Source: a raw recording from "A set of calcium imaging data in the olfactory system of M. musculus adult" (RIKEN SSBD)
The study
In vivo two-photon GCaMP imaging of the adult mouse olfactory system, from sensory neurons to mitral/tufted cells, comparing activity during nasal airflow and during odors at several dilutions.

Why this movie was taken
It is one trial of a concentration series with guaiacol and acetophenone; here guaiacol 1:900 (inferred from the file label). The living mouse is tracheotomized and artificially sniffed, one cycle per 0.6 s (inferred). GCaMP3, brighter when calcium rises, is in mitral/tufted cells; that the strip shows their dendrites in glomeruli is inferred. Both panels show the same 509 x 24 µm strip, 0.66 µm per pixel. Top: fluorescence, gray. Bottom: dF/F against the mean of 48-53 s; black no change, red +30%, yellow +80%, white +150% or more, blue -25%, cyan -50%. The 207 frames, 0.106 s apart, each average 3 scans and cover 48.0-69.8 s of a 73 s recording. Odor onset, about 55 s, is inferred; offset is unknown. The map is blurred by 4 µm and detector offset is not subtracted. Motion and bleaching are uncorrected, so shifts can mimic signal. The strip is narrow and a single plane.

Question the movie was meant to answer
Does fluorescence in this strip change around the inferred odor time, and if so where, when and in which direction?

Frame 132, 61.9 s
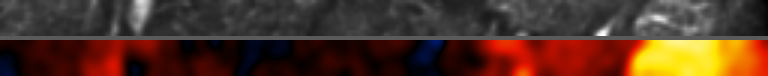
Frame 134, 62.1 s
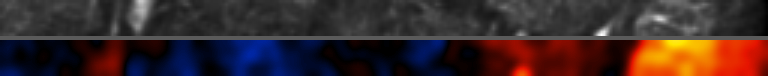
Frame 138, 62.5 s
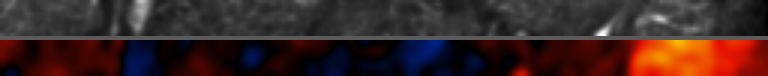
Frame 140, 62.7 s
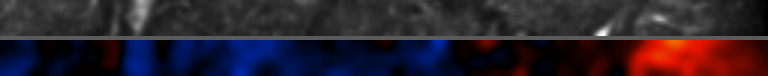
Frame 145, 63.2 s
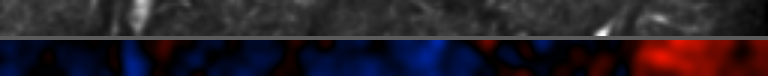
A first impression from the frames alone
The post-odor airflow gain builds over several seconds instead of peaking at release. Seen: sniff peaks grow from just above baseline at 61.8 s to about 6-7% at 62.4 s, 9% at 63.0-63.6 s, 16% at 64.2 s and about 20% near 66.0 s, then stay near 15%. From 64.8 s the signal returns close to baseline in each gap, so the response per sniff changes more than the resting level. The far end is back to its earlier size by 66.6 s, so duration differs by territory. Inference: post-inhibitory rebound of membrane excitability should be largest soon after release. A build-up over about 4-5 s suggests a slow process, such as recovery of transmitter release from GABA-B or dopamine inhibition followed by facilitation, or fading of tonic inhibition. The notes report the overshoot in other trials, but its delayed maximum is unexplained.

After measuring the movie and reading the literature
Airflow signal recovers slowly after one odor trial
After guaiacol ends, sniff-by-sniff calcium peaks in one patch of a mouse's olfactory bulb take about three seconds to climb above their pre-odor size, longer than in the four other trials checked (1.2 to 1.9 seconds), and another odor-driven patch keeps responding through most of that climb; the cause was not tested.

What cannot be tested comes first: there is no sensory-terminal imaging, receptor block, odor trace or repeat of this dilution. The cause of what follows is inference, from five trials of one strip in one mouse.

The neuropil 114-199 µm from the left edge answers every artificial sniff before odor, is damped during guaiacol, and afterwards rides higher. The reader saw its sniff peaks grow over several seconds. They do: 3, 9, 15, 14 and 26% from 61.9 to 64.2 s, against 10 ± 2.3% before odor. None of 55 pre-odor windows rises as fast, and constant sniffs sampled at this frame timing would vary by under 2%. Frame averaging, display gamma and lateral motion do not produce it; a depth change is not excluded.

Two points need narrowing. The late level is reached at 64.2 s, and 66.0 s is one high sniff. And zero is the mean of an oscillating baseline: gaps sat at -11% before odor and near zero after, so the level rose almost as much as the peaks. Fractional sniff amplitude was at its late value by 62.8 s in five of five trials, while the mean lagged in three. Amplitude does end above its pre-odor value in five of five, so there is a gain increase, but it is fast. Slow indicator decay could cause part of the lag of the mean.

The overshoot occurs in four of four other trials, the long climb in none: they recover 1.2-1.9 s after the last suppressed sniff, against 3.1 s here. This trial also differs in its right-hand glomerulus, which stays at +134 to +10% through the very sniffs that grow. Its clearance and neuropil recovery correlate over five trials (r=0.90-0.94).

That relation is suggestive only. It falls to 0.72 without this trial, holds for two adjoining territories of six, and leaves a variable lag; the other strong glomerulus clears on time. I therefore hold at about 45% that suppression lasts longer because part of the odor drive lasts longer. Fading tonic inhibition, which the reader also named, remains open. Recovering or facilitating release fits poorly with an amplitude that returns early. The delay does not refute post-inhibitory rebound, since continuing drive could mask it.

The probable source (Iwata et al. 2017) could not be read. The nearest paper opened reports suppression matched by reduced glutamate and slow returns after odor in mitral/tufted glomeruli; rebound after inhibition is cited elsewhere. What is left is the sniff-by-sniff course of recovery, a modest case of a known kind.

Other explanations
1. Slowly fading tonic inhibition, independent of trailing odor (one option named by the first reader), about 22%. For: the level lags amplitude in 3 of 5 trials; extra lag of up to 1-2 s after clearance. Against: Acp2700 shows no such lag; in Acp8100 neuropil peaks are at plateau by 63.1 s while the thick profile is still at -10%.
2. Slow recovery of release (GABA-B, D2) or facilitation of gain, about 10%. For: gain does end above baseline in 5 of 5. Against: fractional amplitude is at its late value by 62.8 s in 5 of 5.
3. Odor acting directly on sensory neurons with slow unbinding, about 12%. Untested.
4. Indicator and sniff summation: slow GCaMP3 decay makes the mean lag a sudden return of sniff transients by up to about a second. Likely a contributor in all trials, not alone enough for the excess over the other trials here. About 5% as sole cause.
5. Depth shift, blood volume or bleaching, about 4%. Against: lateral stability, territory-specific direction. For: a persistent -10% at x=400-470 in several trials.
6. Chance variation of one trial, about 2% as sole cause; with one trial per dilution it cannot be fully tested.
Post-inhibitory rebound is not refuted by the delay: continuing drive could mask it, and Acp2700 is nearly immediate.

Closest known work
Nearest opened: PMC8059884 (passages): glutamate and calcium imaging of mitral/tufted glomeruli; MT suppression nearly always accompanies reduced glutamate, and some responses return slowly to baseline after offset. Same: suppression and slow tails. Left as new: sniff-by-sniff recovery and overshoot of an airflow response after odor, with amplitude preceding level in 3 of 5 trials; not found in the passages read.
PMC8127944 (passages): cites Cavarretta et al. 2018 for rebound after inhibition in tufted cells; analyses 1 s after the plume.
PMC3610170 (passages): offset can give apparent responses through sniff bursts in awake mice; here sniff period is 0.600 s throughout.
PMC13116878 (passages): summarises airflow responses, citing Iwata 2017.
PMC4585128 (passages): responses reduced for minutes after 30 s odor; opposite sign.
PMC4219419, PMC5719977 (opened; no match for offset or rebound); PMC11908152 (opened; only a reference-list match). PMC7335155, PMC6597857: abstract openings only.

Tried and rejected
Opened four other trials; a fifth was not in the list. Two script failures were rerun (registration; syntax). Recovery measured to the single maximum exaggerates this trial (65.7 s), so recovery to the late plateau (64.3 s) was added. Using 50% recovery gives a negative lag here (-0.53 s), i.e. half of the recovery precedes 10% clearance of the glomerulus. Six candidate driver territories were tried and four gave no relation. Acp300 has a low sniff at 62.5 s and Gua8100 at 66.3 s. The Acp2700 exponential fits hit a bound and are unused. The clearance correlation is post hoc, n=5, and several versions were tried. Linear-fit p values use few, serially dependent sniffs.

